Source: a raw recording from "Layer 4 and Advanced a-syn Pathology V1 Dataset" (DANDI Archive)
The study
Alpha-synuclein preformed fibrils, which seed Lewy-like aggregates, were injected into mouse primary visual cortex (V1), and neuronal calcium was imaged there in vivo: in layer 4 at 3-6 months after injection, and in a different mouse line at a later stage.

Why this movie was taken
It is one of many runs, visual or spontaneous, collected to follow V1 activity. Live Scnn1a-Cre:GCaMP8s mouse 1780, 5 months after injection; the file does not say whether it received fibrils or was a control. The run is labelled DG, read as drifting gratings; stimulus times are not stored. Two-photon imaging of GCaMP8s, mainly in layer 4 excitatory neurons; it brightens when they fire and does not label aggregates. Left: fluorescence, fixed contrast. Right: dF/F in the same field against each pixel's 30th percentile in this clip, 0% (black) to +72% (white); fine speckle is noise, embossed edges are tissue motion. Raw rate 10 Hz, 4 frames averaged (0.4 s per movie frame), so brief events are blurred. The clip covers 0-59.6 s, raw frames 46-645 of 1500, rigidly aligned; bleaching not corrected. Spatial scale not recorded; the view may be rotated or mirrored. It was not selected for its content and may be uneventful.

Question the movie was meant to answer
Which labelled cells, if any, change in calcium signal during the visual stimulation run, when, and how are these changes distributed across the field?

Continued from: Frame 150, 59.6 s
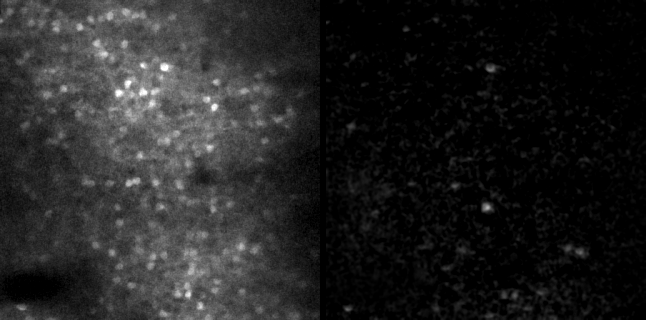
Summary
Layer 4 excitatory neurons of V1 combine thalamic drive with recurrent input, and GCaMP8s reports the calcium that enters when they spike. Here scattered neurons fired in turn against a shared neuropil signal that repeatedly rose and fell. Recruitment was broad twice: through most of the first 7-8 s, with about 20-40 somata above their surroundings, and at 30.4-31.2 s, with more than 30. Otherwise usually fewer than about a dozen stood out. One neuron beside the dense cluster was strong from the start to about 13 s, with dips near 6.4 and 8.0-8.4 s, and a neighbour matched it until about 9 s. Others took over: an upper-edge neuron at 20.0-26.0 s, cells around the small gap at 28.4-31.2 s, and a margin neuron at 42.4-46.8 s and again at 50.0-52.8 s. Neuropil was high at 2.4-5.6 s and rose again near 6.8-7.2, 8.8, 16.8, 21.6, 26.4, 30.4, 39.2, 42.8, 50.4, 51.2, 54.8 and 58.0 s, several times within one 0.4 s frame. The cells kept their sharpness and moved by less than a pixel, so defocus does not explain these rises. The field's dim level fell by roughly a tenth over the clip, so bleaching or dimming probably deepens the later troughs.

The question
The movie answers this partly. It shows which cells changed and when: compact signals over little neuropil are convincing at 9.6 s (the neuron beside the cluster), 45.6 s (the margin and cluster cells) and 59.6 s (a central soma also active at 50.4 s). Active cells were scattered across the field, and the set changed over seconds. Shared rises reached upper and lower tissue, but those at 54.8 and 58.0 s favoured the lower, so input can be regional. Their true size is uncertain, because even the vessel-like shadow changes by a similar percentage. Without stimulus times, no response can be assigned to gratings; a spontaneous run from the same mouse also shows irregular rises, though smaller ones. Nothing here bears on alpha-synuclein, since treatment is unknown.

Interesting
1. The dense cluster is mixed. Of eight of its bright cells, four reached 50% dF/F or more, while four never passed about 35% and rose mostly with the neuropil. Strong expression, nuclear filling or steadily raised calcium could explain the second group. I am confident of the pattern, not its cause. A calcium-insensitive red marker or lifetime imaging, then staining for phosphorylated alpha-synuclein, would test it.

2. Some neurons stayed active for seconds and outlasted the falling neuropil, as at 9.6 s and at 43-47 s, when the margin neuron peaked three times about two seconds apart. This could reflect tuned visual drive, recurrent excitation or hyperexcitability; in somatosensory cortex, fibril-seeded mice showed raised spontaneous activity nine months after striatal injection [PMC8643497]. Repeated firing is fairly likely. Full-rate traces with stimulus times, cell-attached recording and comparison with control mice would separate these.

3. Shared rises differ in how many somata they recruit. At 8.8 s neuropil rose as high as near 3 s, yet about half as many somata stood out as at 7.2 s, whereas the 30.4 s rise recruited over thirty. Axonal or dendritic input that fails to fire local cells could cause this, or a brief change in brightness. I am unsure. A static red reference channel, a laser-power record, running and pupil recordings, and grey-screen runs would test it.

